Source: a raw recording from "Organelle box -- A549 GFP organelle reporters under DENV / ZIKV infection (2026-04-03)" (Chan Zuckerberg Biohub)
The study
Live A549 human lung adenocarcinoma cells, each well carrying one GFP-tagged organelle marker, were imaged in 3D every 6 h on a spinning-disk confocal, in two uninfected wells, a dengue virus well and a Zika virus well.

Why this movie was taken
It is one of many fields in a survey of organelle reporters under infection, and was not chosen for what it shows. This field is from well D6 (Zika virus). With this marker there are 9 Zika, 9 dengue and 17 uninfected fields; fields of one well may overlap and are not independent replicates. Left panel: GFP-tagged MAP1LC3B, a marker for autophagosomes, as a maximum projection that may not span the whole cell depth (gamma 0.7, fixed contrast; the brightest parts can saturate). Right panel: label-free phase of the same field, one plane. Scale 0.352 µm per pixel. Only 4 frames, at 0, 6, 12 and 18 h after the first; filming began a few hours after virus was added, exact delay and dose not given. No channel reports which cells are infected. Cells can move, divide or detach unseen between frames. Bleaching, drift and focus are uncorrected.

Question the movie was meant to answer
Do the distribution and brightness of the MAP1LC3B signal, and the shape and number of the cells, change or stay the same over 18 h in a Zika-virus well, and how does this compare with uninfected and dengue wells?

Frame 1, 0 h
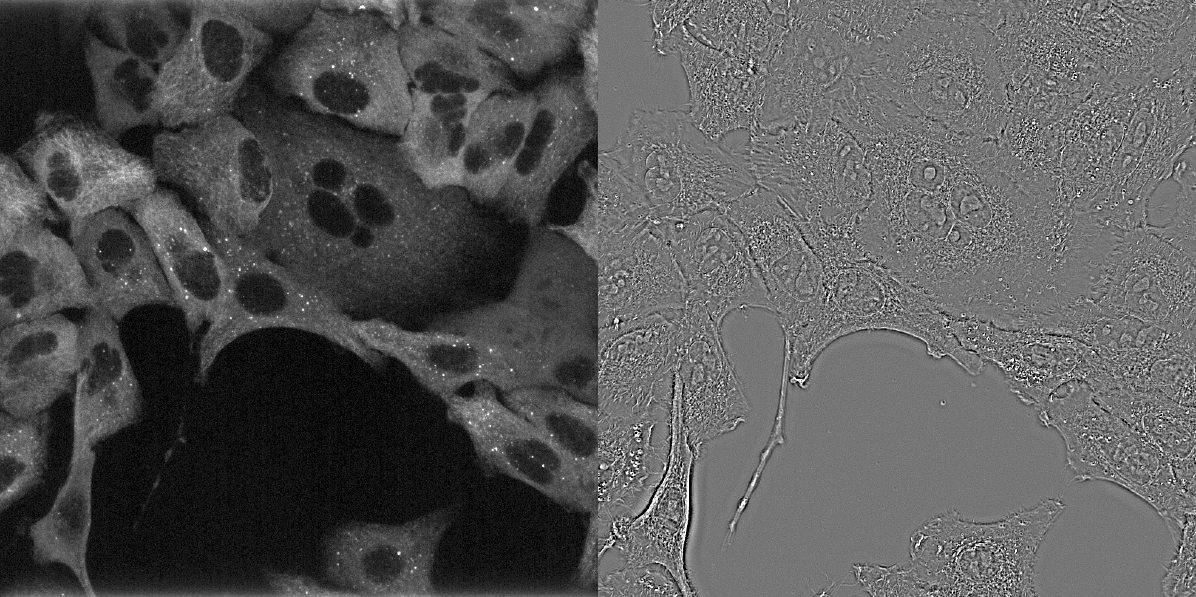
These A549 cells carry GFP-MAP1LC3B, which reports one step of autophagy. In autophagy generally, soluble LC3 is lipidated onto a forming double membrane, so diffuse signal gathers into puncta that fade once lysosomes degrade the contents. Puncta therefore show a balance: more could mean faster formation or slower clearance, and some could be protein aggregates. Zika virus replicates on remodelled ER membranes and, in other work, perturbs autophagy and ER turnover; the experiment asks whether that shows here as redistributed LC3 or altered cells.

At this first time point, already a few hours after virus addition, most LC3 is still cytosolic: it fills the cytoplasm and leaves the nuclei dark. Several cells show a fibrous texture, probably LC3 along microtubules, which it was first found to bind. Small puncta, probably autophagosomes, are numerous in some cells and sparse in neighbours, so basal autophagy or reporter level varies between cells. Puncta overlying nuclei may lie above or below them in the projection.

The cells are spread and attached around open gaps, without widespread rounding or large vacuoles. One giant cell holds several nuclei or nuclear lobes, and others have lobed nuclei; A549 cultures can contain such cells without virus, so this cannot identify infection.

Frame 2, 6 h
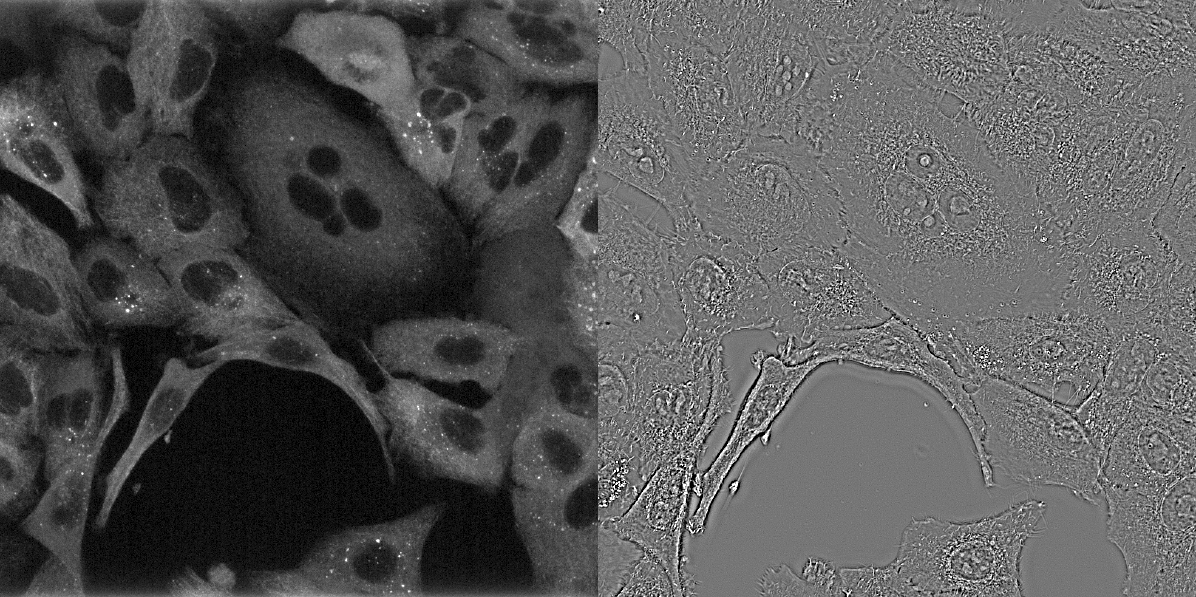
Autophagy has become more uneven between cells rather than rising across the field. In a few cells LC3 puncta are gathered beside the nucleus, while most cells keep mainly cytosolic LC3 and the giant cell has lost nearly all the fine puncta it held at 0 h. In other cells, autophagosomes travel along microtubules toward the centrosome, where lysosomes concentrate, so these clusters probably mark that region; more formation, slower clearance or simple regrouping could each produce them. Diffuse LC3 is dimmer in many cells and the fibrous texture weaker, but bleaching or focus could contribute.

One upper cell is probably in mitosis. It has lost its dark nuclear outline, soluble LC3 fills the former nuclear space, and a bright central body, probably the spindle region, borders a dark band that would be the chromosomes. At this place at 0 h lay a cell with one oval nucleus and many puncta; now almost no puncta remain, which fits the known repression of autophagosome formation in mitosis [PMC7138195]. The cell stays flat instead of rounding up.

The cells also migrate and rearrange: spindle-shaped cells now stretch along the open gap, where a thin process had extended before. The giant cell keeps its separate nuclear lobes and stays attached. There is no widespread rounding or loss, and nothing here can be assigned to Zika without the control wells.

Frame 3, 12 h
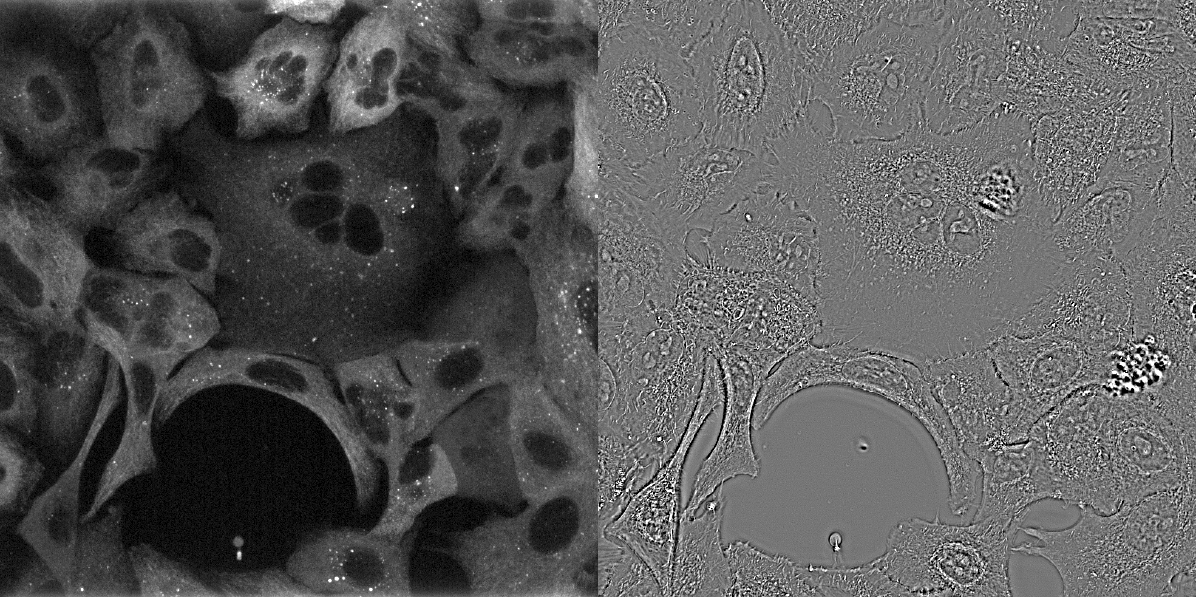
The probable mitosis seen at 6 h appears to have ended in two cells. At its place lie two adjacent bright cells whose nuclei again exclude LC3 but are lobed or in pieces, as can follow faulty chromosome segregation. Both hold many LC3 puncta, which fits autophagosome formation resuming after division. Their kinship is unproven over a 6 h gap, and lobed nuclei were already present in other cells at 0 h.

Autophagy elsewhere stays patchy. In the giant cell LC3, almost wholly diffuse at 6 h, again marks scattered puncta around the nuclear lobes, about as many as at 0 h, and now also two clusters. The scattered puncta are probably autophagosomes, from faster formation or slower clearance. The right-hand cluster coincides with a compact, granular clump in phase, probably remains of a dying cell lying on the giant cell or engulfed by it. Its LC3 could belong to those remains or, as in other phagocytosing cells, coat the engulfing membrane.

A second such clump lies among cells lower right, so death is possible but scattered; cause and origin are unknown.

Neighbours have narrowed the open gap by roughly a third or more. Its smooth upper edge is one long, arched cell with a single nucleus, which suggests tension within that cell as it spans its attachments. Without control wells, none of this can be assigned to Zika.

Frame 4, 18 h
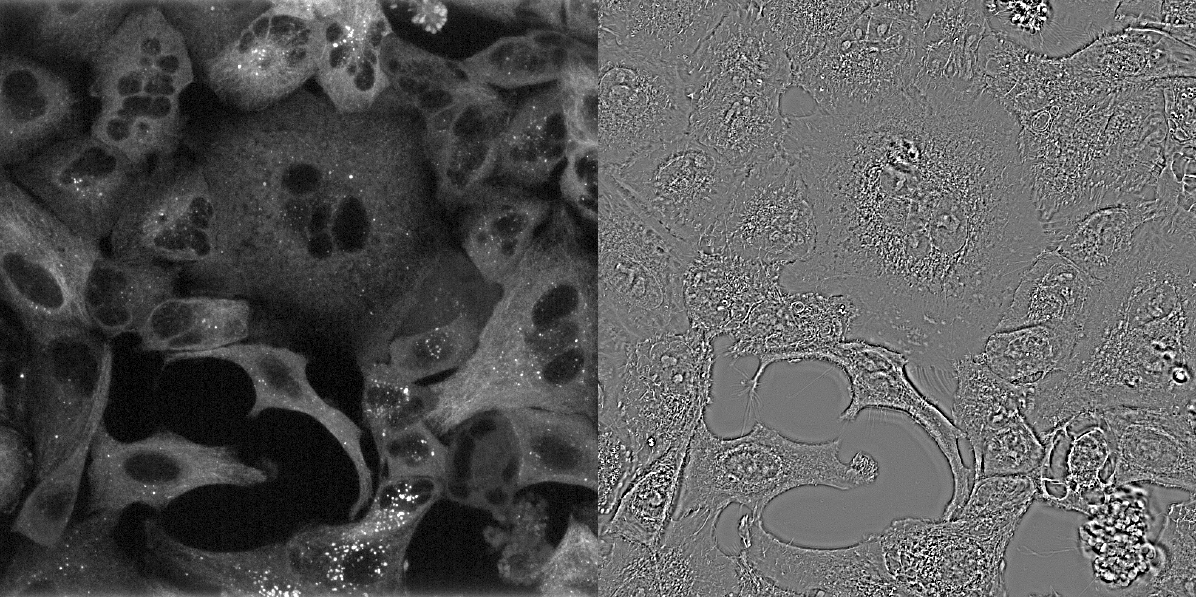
Autophagic structures have built up strongly in a few cells: the cell bordering the gap's lower edge, which held a handful of bright LC3 puncta at 12 h, now has several times as many, and a small neighbour beside it is packed too. These two account for most of the field's gain in the brightest puncta. Faster formation or blocked lysosomal clearance could each explain this, as could LC3 on damaged endolysosomes or in aggregates. The two bright upper cells show no such overall gain. In the giant cell the two clusters have dispersed while finer scattered puncta persist, and a smaller dense clump lies by its nuclei, perhaps partly digested remains.

An upper-left cell, probably the one with a single oval nucleus at 12 h, now has many round LC3-free compartments and no separate intact nucleus, which favours nuclear fragments after faulty mitosis over vacuoles.

Beside the lower-right opening, an LC3-dim cell has large, sharply outlined, clear compartments around a granular body, the longest about 20 by 5 µm. These may be vacuoles, as Zika produces from the ER in other work [PMC6971992], or fluid spaces around a shrinking cell.

Cell death looks more advanced: a large blebbed, LC3-containing mass lies where a spread cell sat at 12 h, the opening beside it has widened, and another clump lies at the top.

The arched cell has thinned between its attachments while a neighbour extends into the gap. Assigning any of this to Zika needs the control wells.

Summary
GFP-LC3 reports autophagy through its position: soluble LC3 is diffuse, while LC3 lipidated onto autophagosome membranes forms puncta, which normally fade as lysosomes degrade them. At 0 h most LC3 was cytosolic, with a fibrous, probably microtubule-associated pattern in some cells and puncta in several, including fine ones in the giant multinucleated cell. By 6 h puncta had clustered beside nuclei in some cells and nearly vanished from the giant cell, while one upper cell was probably in mitosis, with no nuclear outline and almost no puncta. At 12 h two adjacent cells with lobed nuclei and many puncta lay in its place, and the giant cell again carried scattered puncta plus two clusters, one at a dense clump; by 18 h the clusters had dispersed. At 18 h bright puncta built up mainly in one cell at the gap's lower edge and its small neighbour, through faster formation, slower clearance or another LC3-positive structure.

The cells meanwhile migrated and reshaped around a gap that narrowed but did not close. Dense clumps, probably dying cells or remains, appeared at 12 h; by 18 h a large blebbed mass and a cell with big clear compartments lay beside a widening opening, while most cells stayed attached.

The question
The movie answers partly. Within this field, LC3 distribution changes cell by cell. The number of bright puncta dips at 6 h and ends about 40% above the start (88, 66, 90 and 126 detected), and most of the late gain in the brightest ones comes from two cells. The typical grey-level-derived brightness of cell-covered area falls by about a fifth, which bleaching, spreading or focus could explain. Cell-covered area grows from about 72% to 84%; cell number cannot be judged reliably, but there is no mass loss.

A limited comparison used three uninfected fields (two wells), one dengue field and a second Zika field. It shows no Zika-specific LC3 rise: bright puncta per 1,000 µm² of cell went from 2.8 to 3.4 here, 4.0 to 5.2 in the other Zika field, 3.1 to 5.6 with dengue, and 2.0 to 3.3, 5.2 to 4.2 and 4.3 to 4.1 without virus. Cells packed with puncta, lobed nuclei, mitoses and dying cells also occur without virus. Large, sharply outlined clear compartments beside dying cells were seen at 18 h in both Zika fields but not in the other fields examined, and cells look more granular in phase there by 18 h, though focus could contribute. In other work, Zika-infected A549 cells begin to lose impedance, as they round up, at about 24 h [PMC9431523], so these may be early damage. Few fields were compared, infected cells are unmarked, and fields of one well are not replicates, so this remains suggestive.

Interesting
1. The upper cell at 6 h resembles a flat mitotic cell in an uninfected field, and the pair in its place at 12 h has lobed nuclei. The upper-left cell's many LC3-free compartments at 18 h, without an intact nucleus, may have the same origin. Zika causes extra centrosomes, multipolar spindles or micronuclei in some other cells [PMC5303270, PMC5180086], but lobed nuclei also occur here without virus. Confidence is high for mitosis, moderate for faulty division and low for a viral cause. A chromatin marker filmed every few minutes, with viral antigen staining, would test this.

2. The clear compartments beside the lower-right opening at 18 h may be ER-derived vacuoles, which Zika induces in other work [PMC6971992], or fluid spaces around a dying cell. Confidence is low. An ER or membrane marker with viral antigen, and counts across all fields, would separate them.

3. The giant cell's LC3 clusters dispersed between 12 and 18 h, as the clump beside one of them gave way to a smaller dense clump. It may have engulfed and digested a dying neighbour, with LC3 coating the phagosome. Confidence is low, since the clump could have moved or lain on top. Z-stacks, a lysosome marker and ATG16L1 loss or mutation would test it.

